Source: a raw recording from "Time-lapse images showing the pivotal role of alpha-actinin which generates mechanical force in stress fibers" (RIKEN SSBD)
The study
The authors examine the actin crosslinker alpha-actinin in mouse C2C12 myoblasts, comparing cells expressing an shRNA against all four isoforms (knockdown, not knockout) with cells expressing a non-targeting shRNA. The recordings are confocal time-lapse of stress fibers, FRAP of GFP-actin, and phase-contrast migration movies on fibronectin-coated glass or soft gel.

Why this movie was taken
It is one of several control recordings for a single-cell migration assay, to be compared with knockdown cells and with glass. Live non-targeting shRNA cells were seeded sparsely on a 2.3 kPa fibronectin-coated polyacrylamide gel and grown overnight. Grey is phase contrast (Nikon BioStation IM, 37 C, 5% CO2), with no fluorescent marker. Single panel, 0.441 µm per pixel, field 353 x 265 µm; 25 frames, 10 min apart, 0 to 240 min. No stimulus or drug is recorded. One of 7 focal planes (2 µm apart) is shown per frame; the chosen plane changes at frame 5 (40 min), so a focus or halo step there is processing. Contrast is fixed, bright halos may clip, and drift and background are uncorrected. Whole-field brightness changes are probably instrumental, and stationary blurred rings probably optical or out-of-focus material (both inferred).

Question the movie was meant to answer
How do control myoblasts change shape and position on a soft gel over four hours, if at all?

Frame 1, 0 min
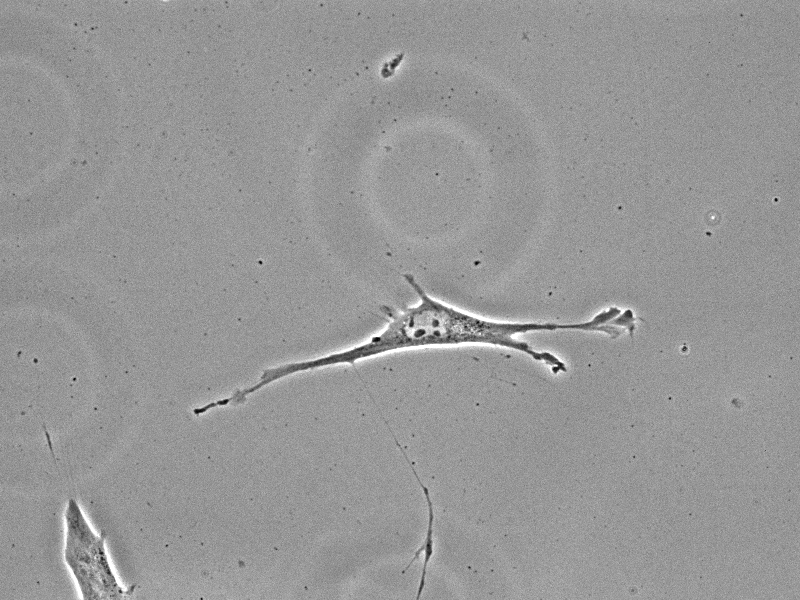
The myoblast at the centre is spread along one long axis, held between adhesive ends and pulling inward on them. In cells like this, integrins grip fibronectin, actin polymerization pushes protrusions out, and myosin II pulls on actin bundles that alpha-actinin crosslinks. Net movement requires one end to hold while another lets go. A 2.3 kPa gel yields under that pull, which in many adherent cells limits adhesion growth and spreading; C2C12 cells on fibronectin gels spread less on softer ones and stay round at 0.5 kPa [PMC12120709]. This control cell should have its normal alpha-actinin, so the movie sets the baseline for the knockdown.

The cell spans roughly 200 µm, and its smoothly concave edges between processes fit a contractile cortex under tension, though phase contrast shows neither stress fibers nor force. The nucleus holds several dark nucleoli, with granular organelles crowded on the side facing two branches. One branch ends in a small fan, probably a lamellipodium; the other ends in a dense, knobby tip that could be ruffling or retracting. A single long process extends the opposite way, and short spikes leave the body near the nucleus. With ends competing, front and rear cannot yet be assigned.

A thin strand links the body to a slender process below, whose owner is unclear. A second cell, partly in view, trails fine fibers, probably left by earlier retraction.

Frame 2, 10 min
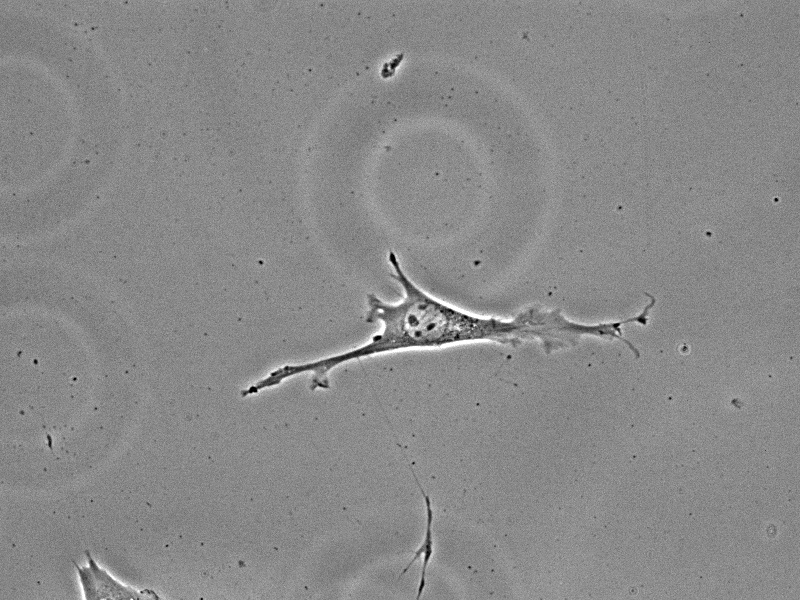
The myoblast is rebuilding its ends while its body stays put. The long process has pulled in by roughly 23 µm, so adhesions there have probably let go under myosin II pull, and a small ruffled protrusion now sits along its shaft. On the opposite side, the knobby branch is gone, either withdrawn or absorbed, which favours retraction. A thin, ragged veil now spreads from the remaining arm, probably a lamellipodium driven by branched actin, and the fan beyond it has become narrow curved tips reaching slightly farther out.

The spike beside the nucleus has lengthened by over 10 µm. The nucleus has hardly moved, though its nucleoli are rearranged, perhaps by nuclear rotation. Retraction at one end and spreading at the other hint at polarity, but the body has not yet followed.

The second cell has withdrawn about 23 µm, and the dark tip at the end of one of its fibers is now an isolated fragment, which supports the earlier reading of those fibers as retraction products.

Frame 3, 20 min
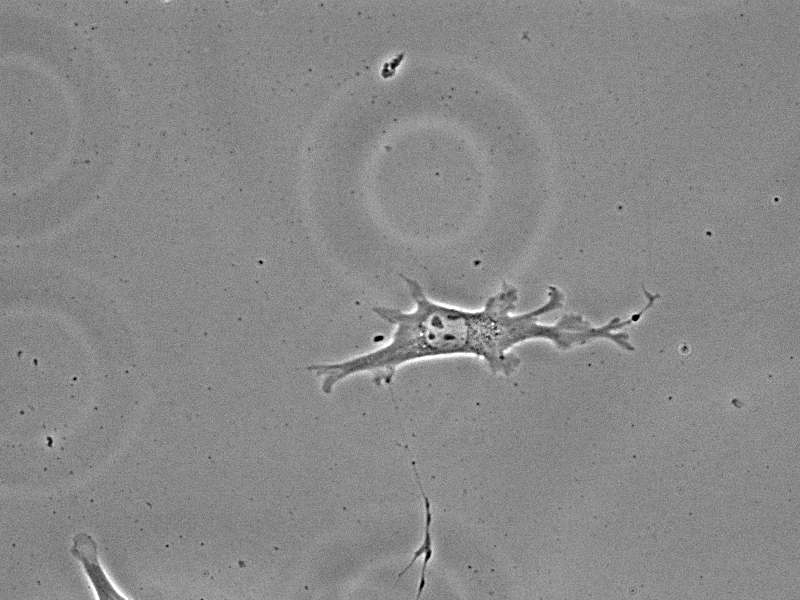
The myoblast has now moved its body: the nucleus has advanced roughly 10 µm toward the branched arm, while the long process behind it shortened by another 30 µm or so. Gel particles stayed put, and the cell edge has pulled clear of one beside it, so this is cell movement rather than drift. Probably trailing adhesions released, letting myosin II contraction draw the body toward ends that still held.

Front and rear remain only loosely defined. The ragged veil has given way to ruffled lobes on both flanks and a new hooked side arm, suggesting actin assembly at several competing sites. At the arm's end, a beaded, forked strand still connects to the cell and reaches about as far out as before, so the leading contacts held although little cytoplasm fills them. The spike beside the nucleus has shortened while its neighbour extends.

The strand's upper end shifted with the body, which supports a physical attachment. The second cell has re-extended a blunt, rounded process.

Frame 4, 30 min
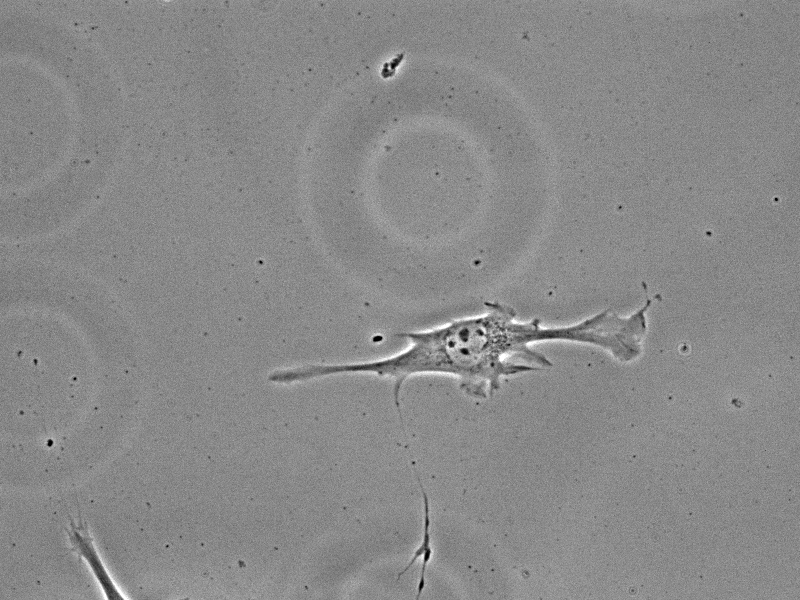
The myoblast is lengthening at both ends while its body keeps advancing, so it is more polarized in shape but not committed to one front. The nucleus has moved another 12 µm or so toward the branched arm, whose split tip has consolidated into a broad fan, probably a lamellipodium driven by branched actin. The fan now spreads up to the beaded strand ahead of it, whose outer end has broken into separate beads, so the inner contacts were taken back into the fan while the outermost were probably left behind.

The opposite process reversed its retraction: its forked tip became a single blunt rod and grew about 18 µm outward. Contraction alone would not push a tip outward, so it has probably resumed protruding there and may resist the body's advance.

The hooked side arm and the spikes by the nucleus have largely withdrawn, while pointed protrusions appeared on the lower flank. The lower strand now joins a curved, tapering process, strengthening the case for attachment. The second cell's blunt end is replaced by fine spikes reaching past its old edge, either filopodia or fibers left by unseen spreading and withdrawal.

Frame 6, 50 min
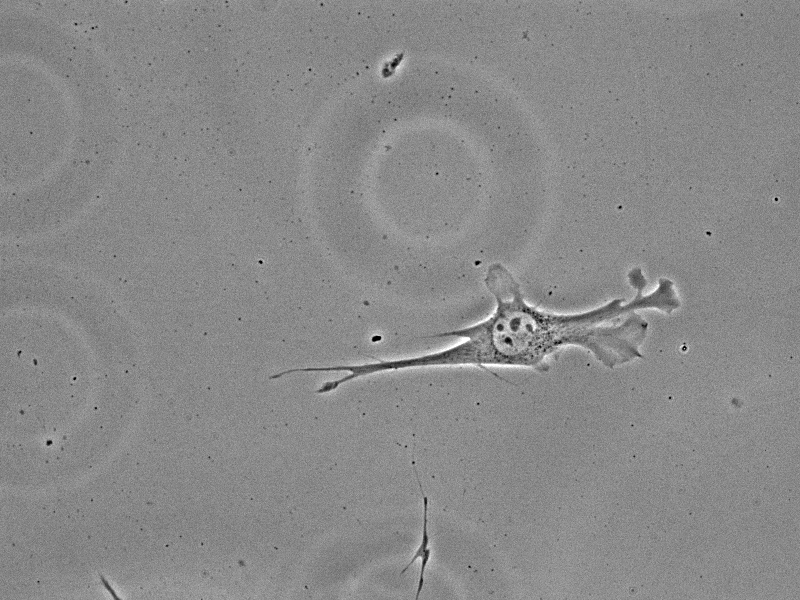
The myoblast now behaves as a directionally migrating cell: its nucleus has advanced about another 20 µm toward the branched arm, at roughly 8-13 µm per 10 min. The rear's earlier regrowth did not noticeably slow it. The rear first pulled in by about 12 µm, then split into a retracting knobby tip and a thin branch reaching back to the old tip position, so rear adhesions probably release piecemeal while protrusion there persists.

At the front, the single fan gave way to a broad veil beside the organelles, which then resolved into two arms, one ending in flared tips and the other in a wide lamellipodium-like fan. A new 18 µm lobe beside the nucleus shows that side protrusion is still permitted. Competing fronts probably share the load pulling the body forward.

The cell lost its strand by 40 min, yet the lower process stayed put, so that process is anchored independently or is a cell remnant. The second cell withdrew about 20 µm, mostly early.

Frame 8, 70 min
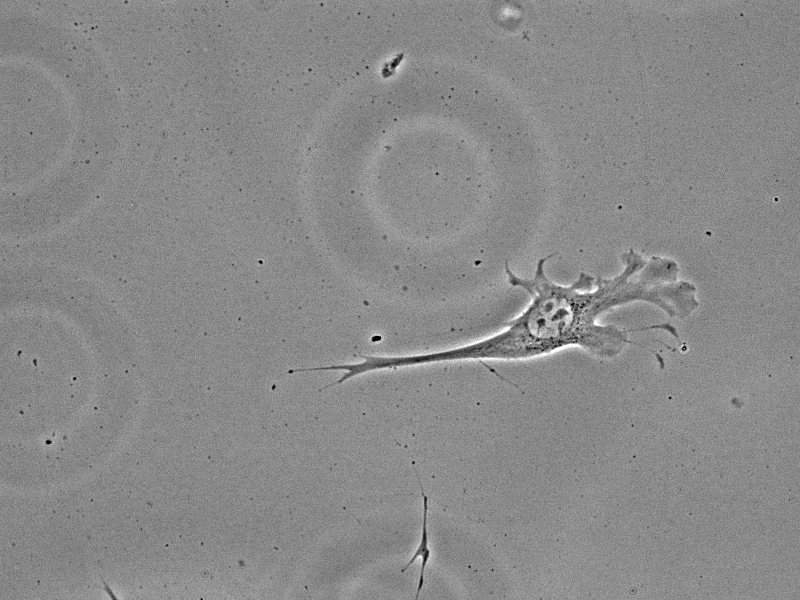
The myoblast is settling the competition between its two front arms. It carries on migrating, with the nucleus advancing about 17 µm, a little slower than before. The fan nearer the lower flank first collapsed into a narrow forked arm, then withdrew by 70 min, leaving dark fragments and thin fibers on the gel. Adhesions at that tip probably held longer than the cytoplasm behind them, which contraction pulled away.

The other arm kept its grip, broadened into a two-lobed, lamellipodium-like fan and reached roughly 8 µm farther. As its rival let go, the nucleus veered toward this arm, which supports the idea that both had shared the pull.

Steering stays open: a ruffled veil on the lower flank has become a rounded lobe, while the side lobe beside the nucleus shrank to curved horns. The tail lost its knob and its thin tip shortened by about 9 µm, less than the nucleus advanced, so rear release lags behind. The second cell withdrew slightly; the lower process is unchanged.

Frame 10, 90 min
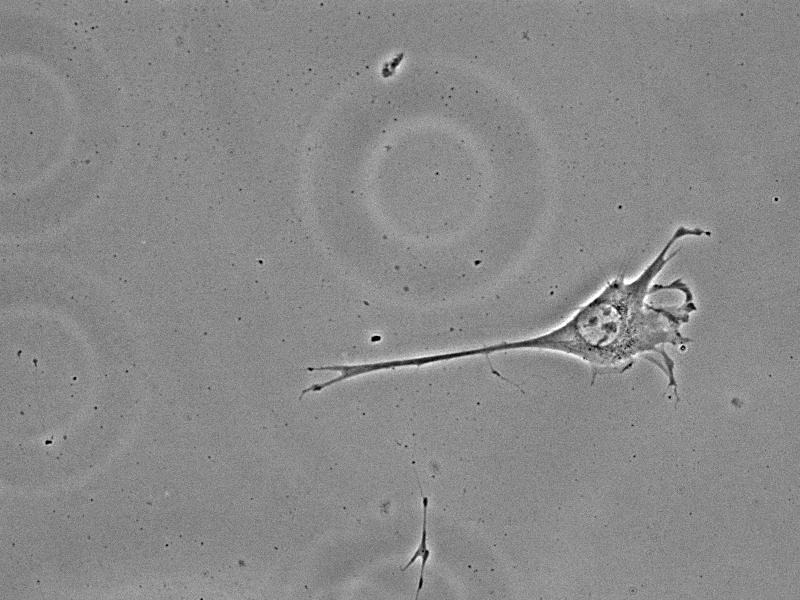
The myoblast has reopened the contest at its front, so I was early in saying it was being settled. By 80 min the rounded lower lobe had spread into a broad, smooth-edged veil with organelles crowded at its base, probably a lamellipodium driven by branched actin. By 90 min it had shrunk to a ragged edge with spikes and a forked side arm, as if its adhesions could not hold what actin had built.

The favoured arm broke up into lobes, then became one narrow process reaching nearly 20 µm farther out, while its other tips collapsed into a loop of thin strands that may still be tethered to the gel.

Even so, the nucleus advanced about 22 µm, roughly 13 then 9 µm, slowing as the veil collapsed. Behind it the tail thinned and stretched: one tip withdrew about 8 µm, but its sister branch grew about 10 µm, so rear anchorage was renewed rather than released. The horns beside the nucleus are gone, and the second cell has left the field.

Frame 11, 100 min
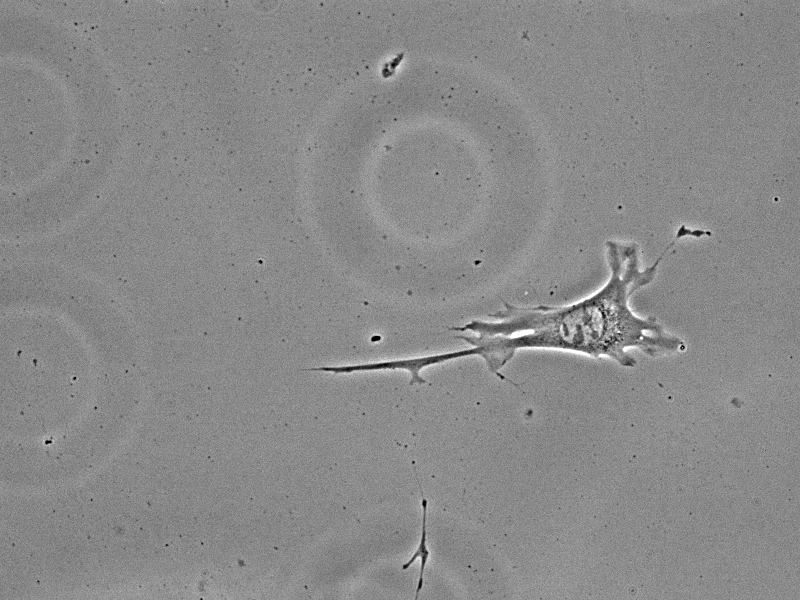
The myoblast has lost its steady forward drive and is protruding from its rear: the nucleus moved about 7 µm back toward the tail, its first clear reversal, while nearby gel particles stayed put. The narrow front arm withdrew, leaving its dark tip stuck to the gel on a thin strand. The tip's adhesions evidently outlasted the cytoplasm behind them, and losing that load probably let the still-anchored tail pull the body back.

Finger-like lobes now extend roughly 40 µm along the tail side, and small triangular veils rise from the tail shaft. Polymerizing actin probably built these, as tail recoil alone would not create new side protrusions; ten-minute sampling cannot tell whether they preceded the front's failure.

The front is not abandoned: a square-ended lobe and another lobe replaced the loop and forked arm, and the organelles still sit ahead of the nucleus. One tail branch withdrew while the other held. The directional migration I described at 50 min was therefore temporary.

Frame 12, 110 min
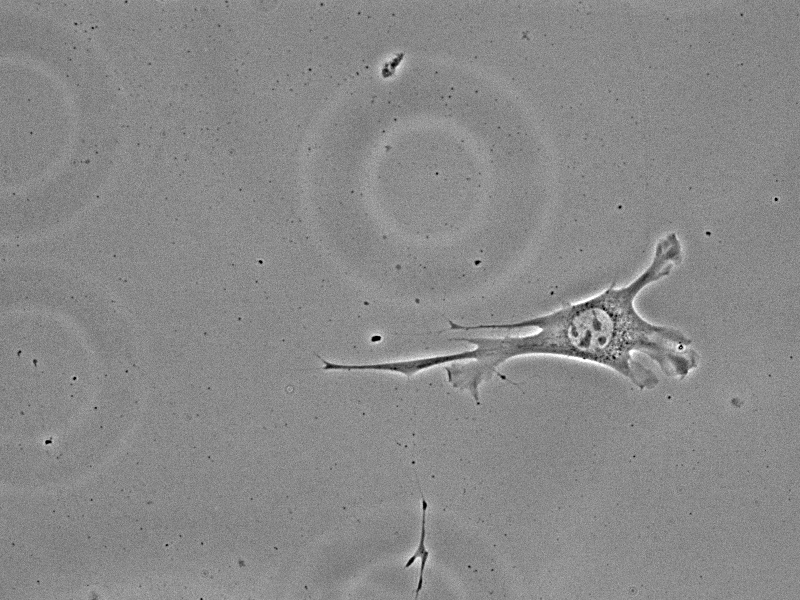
The myoblast is re-establishing its front: the nucleus has moved about 4 µm forward, recovering roughly half of the reversal, while most rear protrusions have failed to consolidate. The square lobe and strand-bearing arm have been replaced by one tapered arm with a flared tip, which now reaches where the dark tip had been tethered. That tip was therefore not permanently abandoned as I implied; it was probably reincorporated, though it could have detached unseen. On the lower front, two lobes spread into thin, partly ruffled sheets, one advancing about 10 µm, probably by branched actin assembly.

Behind the nucleus, the finger-like lobes narrowed to taut processes whose forked main tip stayed near its old position, as if contraction emptied them while end adhesions held. The tail tip withdrew several micrometres, yet a ragged veil grew from its base, so rear protrusion persists. The nucleus is rounder, perhaps reflecting altered tension around it, although rotation or tilt could contribute.

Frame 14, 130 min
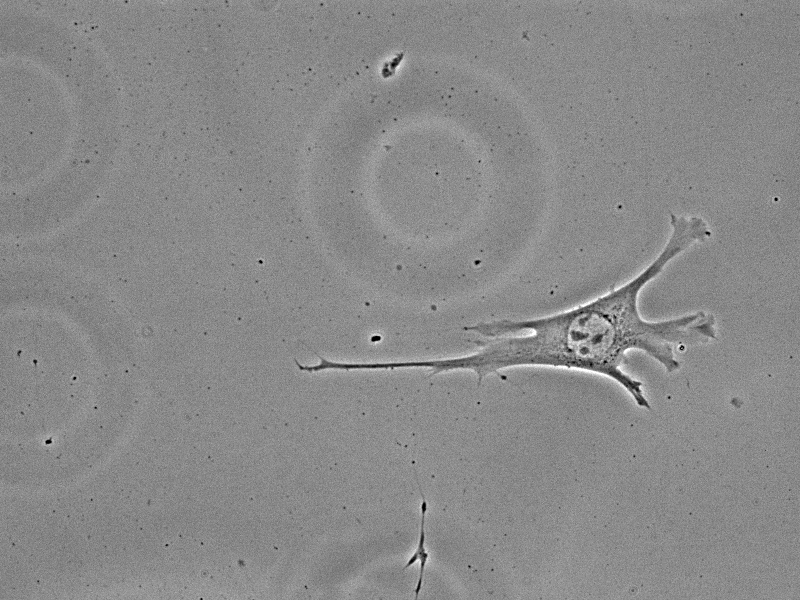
The myoblast is stretching in place: both ends extend while the nucleus gains no ground along the long axis, shifting only about 3 µm toward the lower flank. Traction from opposite ends is probably nearly balanced, so the front rebuilding I described at 110 min restored protrusion but not travel. The nucleus is still being worked on: its nucleoli keep their arrangement but have swung together by about 65°, so it rotated within the cell rather than merely tilting. In isolated Caco-2 cells, actomyosin drives such turning [PMC12387757]; the drive here is not visible.

At the front, the upper arm first split into a thin curved spike, a blunt tip and a ragged side lobe, then consolidated by 130 min into one broad fan about 15 µm farther out, probably a branched-actin lamellipodium. The two other fronts followed the familiar spread-then-collapse cycle: a rounded middle fan became a forked arm, and a wide lower veil shrank to a dark, jagged stub, as if its adhesions never matured.

At the rear, the ragged veil folded into a thin loop and vanished, and the shorter prong withdrew about 7 µm. Yet the tail tip grew roughly 10 µm, mostly in the last 10 min, while its shaft thinned, so a renewed anchor still opposes the front.

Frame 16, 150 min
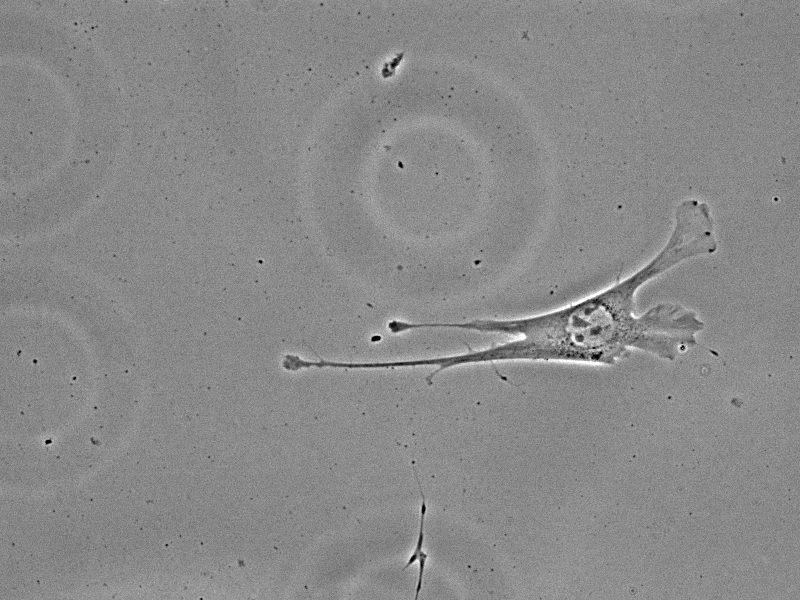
The myoblast is now building a second rear anchor, so it stays caught in a tug-of-war: the nucleus made no headway along the axis and shifted only about 5 µm toward the upper flank. The shorter rear prong, which I had treated as failing, grew about 33 µm, first as ruffled lobes and then as a thin shaft with a dense knob. Actin assembly probably carried the tip out, with tension then narrowing the shaft behind its adhesions. The main tail tip advanced another 6 µm and also ended in a knob.

At the front, the middle arm collapsed to a tapering strand by 140 min, then respread as a two-lobed fan, leaving a dark fragment ahead. The lower front spread a veil, then withdrew nearly completely. Only the upper arm lasted, its fan broadening and advancing about 6 µm, which may explain the nucleus's sideways drift. The nucleoli held their pattern but turned on together by another 20-30° in the same sense, nearly all after 140 min or close to it, so the nucleus goes on rotating, more slowly, while the cell as a whole stays in place.

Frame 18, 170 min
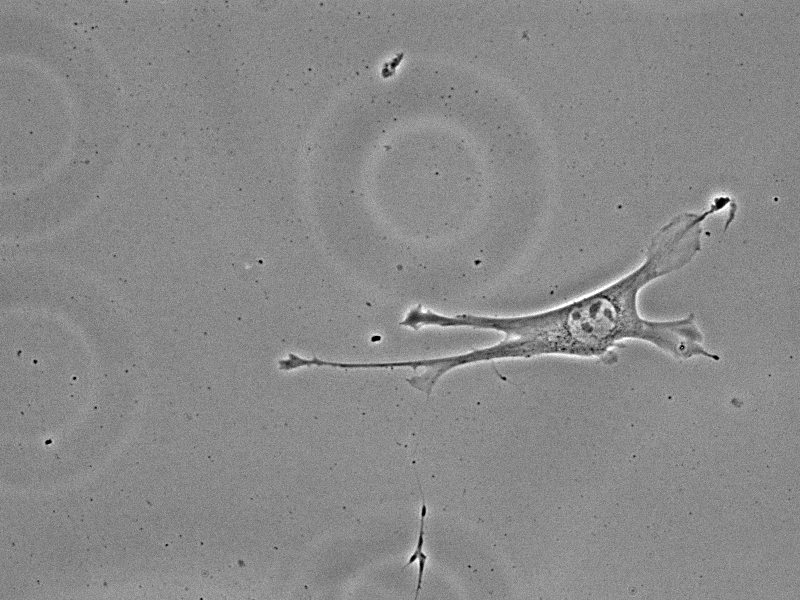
The myoblast remains locked in its tug-of-war, remodelling nearly every end while its nucleus shifts only about 2-3 µm toward the upper flank. The nucleus does not rest, however: its nucleoli swung together by about 70° in the same sense as before. Rotation without travel suggests that cytoskeletal forces are uneven around the nucleus even while the pulls on the cell as a whole nearly cancel.

The upper arm proved no exception to the cycle of spreading and collapse: by 160 min it had narrowed and pushed a ruffled tip roughly 10-15 µm outward, then the tip pulled back into a dense knob with a hooked strand. A thin veil respread behind the knob, probably by branched actin assembly, so the arm keeps a foothold while rebuilding.

The middle fan collapsed to a strand by 160 min and reopened by 170, its dark tip now where the isolated fragment lay, which favours reattachment or reincorporation. The lower front spread a veil, then shrank to a stub.

At the rear, the shorter prong withdrew about 6 µm and its shaft thickened, suggesting partial release, but the main tail held and a triangular veil grew from its shaft. A faint strand may link this veil to the lower process.

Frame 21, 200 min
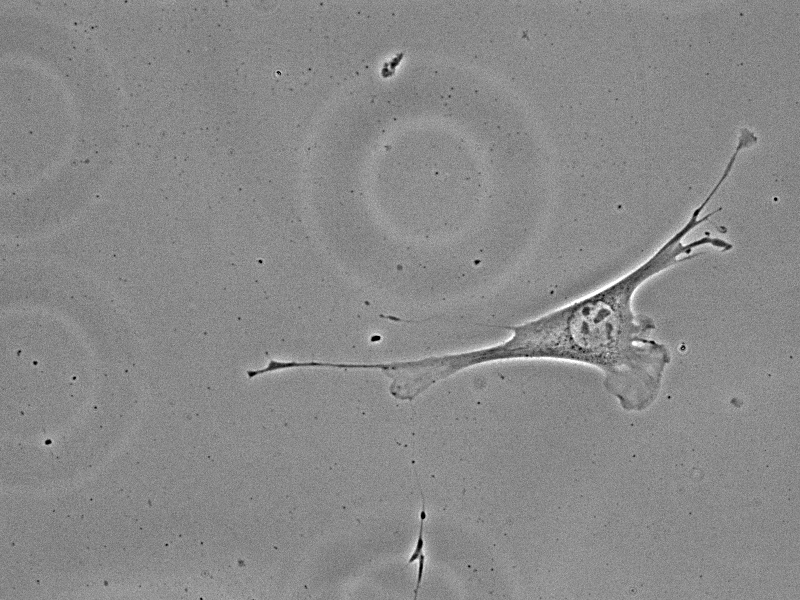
The myoblast has let go of its second rear anchor, yet the body is not released: the nucleus shifted only 2-3 µm, toward the lower flank, while turning a further 40° or so in the same sense, mostly after 180 min. The shorter prong emptied into a knob by 180 min, crept back, then snapped in by roughly 30 µm between 190 and 200 min. It left a fragment on a thin thread, so the tip's adhesions probably outlasted the cytoplasm pulled from behind them. The anchor I described at 150 min was therefore temporary.

The main tail probably took up that load, as its tip advanced about 14 µm while its shaft veil broadened.

In front, the upper arm traded its knob for a fan, then a taut process reaching over 30 µm farther. The cell's span grew from about 215 to 245 µm, so it is elongating rather than travelling. The middle arm thinned, rethickened and withdrew. By 190 min thin sheets had opened between these two arms, and by 200 min they had shrunk back, leaving a short, dark-tipped side branch on the upper arm. The lower front spread, collapsed, and respread by 200 min into its broad veil, probably a branched-actin lamellipodium not yet shown to hold.

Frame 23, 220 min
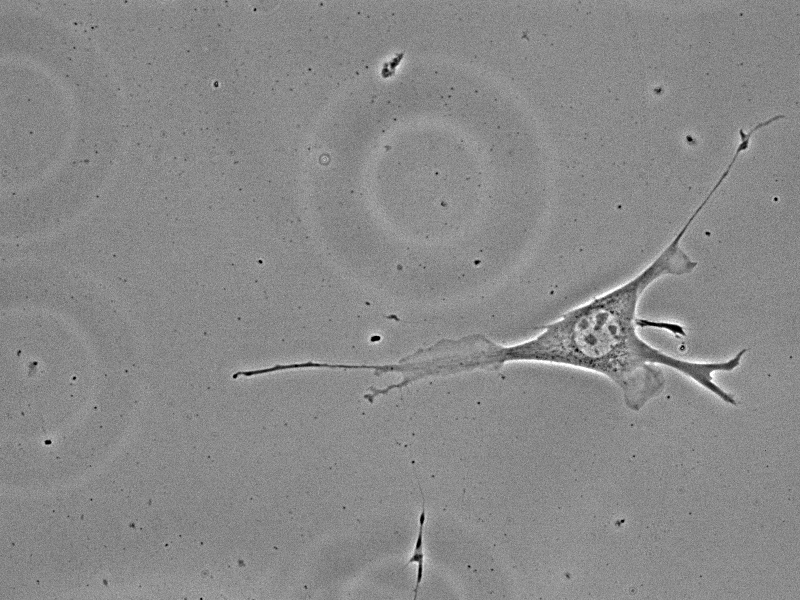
The myoblast has turned its lower front into a pulling arm and remains stretched between three anchors. By 210 min the lower veil had advanced roughly 18 µm as a broad sheet perforated by gaps. By 220 min it had condensed into a dense stub and a thick forked arm reaching about 15 µm farther. Branched actin probably built the sheet, then contraction gathered it between the few sites that gripped, so this veil partly held, unlike its predecessors. The body became triangular and the nucleus shifted about 4 µm toward the lower flank, mostly in the last 10 min, consistent with traction from that arm. In those same 10 min the nucleus turned back by about 20°, against its long-running sense of rotation, as might follow from that new pull.

The upper arm thinned, yet a fine filament extended about 20 µm past its knob. The dark side branch on the upper arm withdrew, and a lobe opened near its base. The tail tip gained about 7 µm while its shaft spread a wide new veil opposite the old one, now a ragged process. Rear protrusion therefore still offsets the front, and the cell spans nearly 270 µm with little net travel.

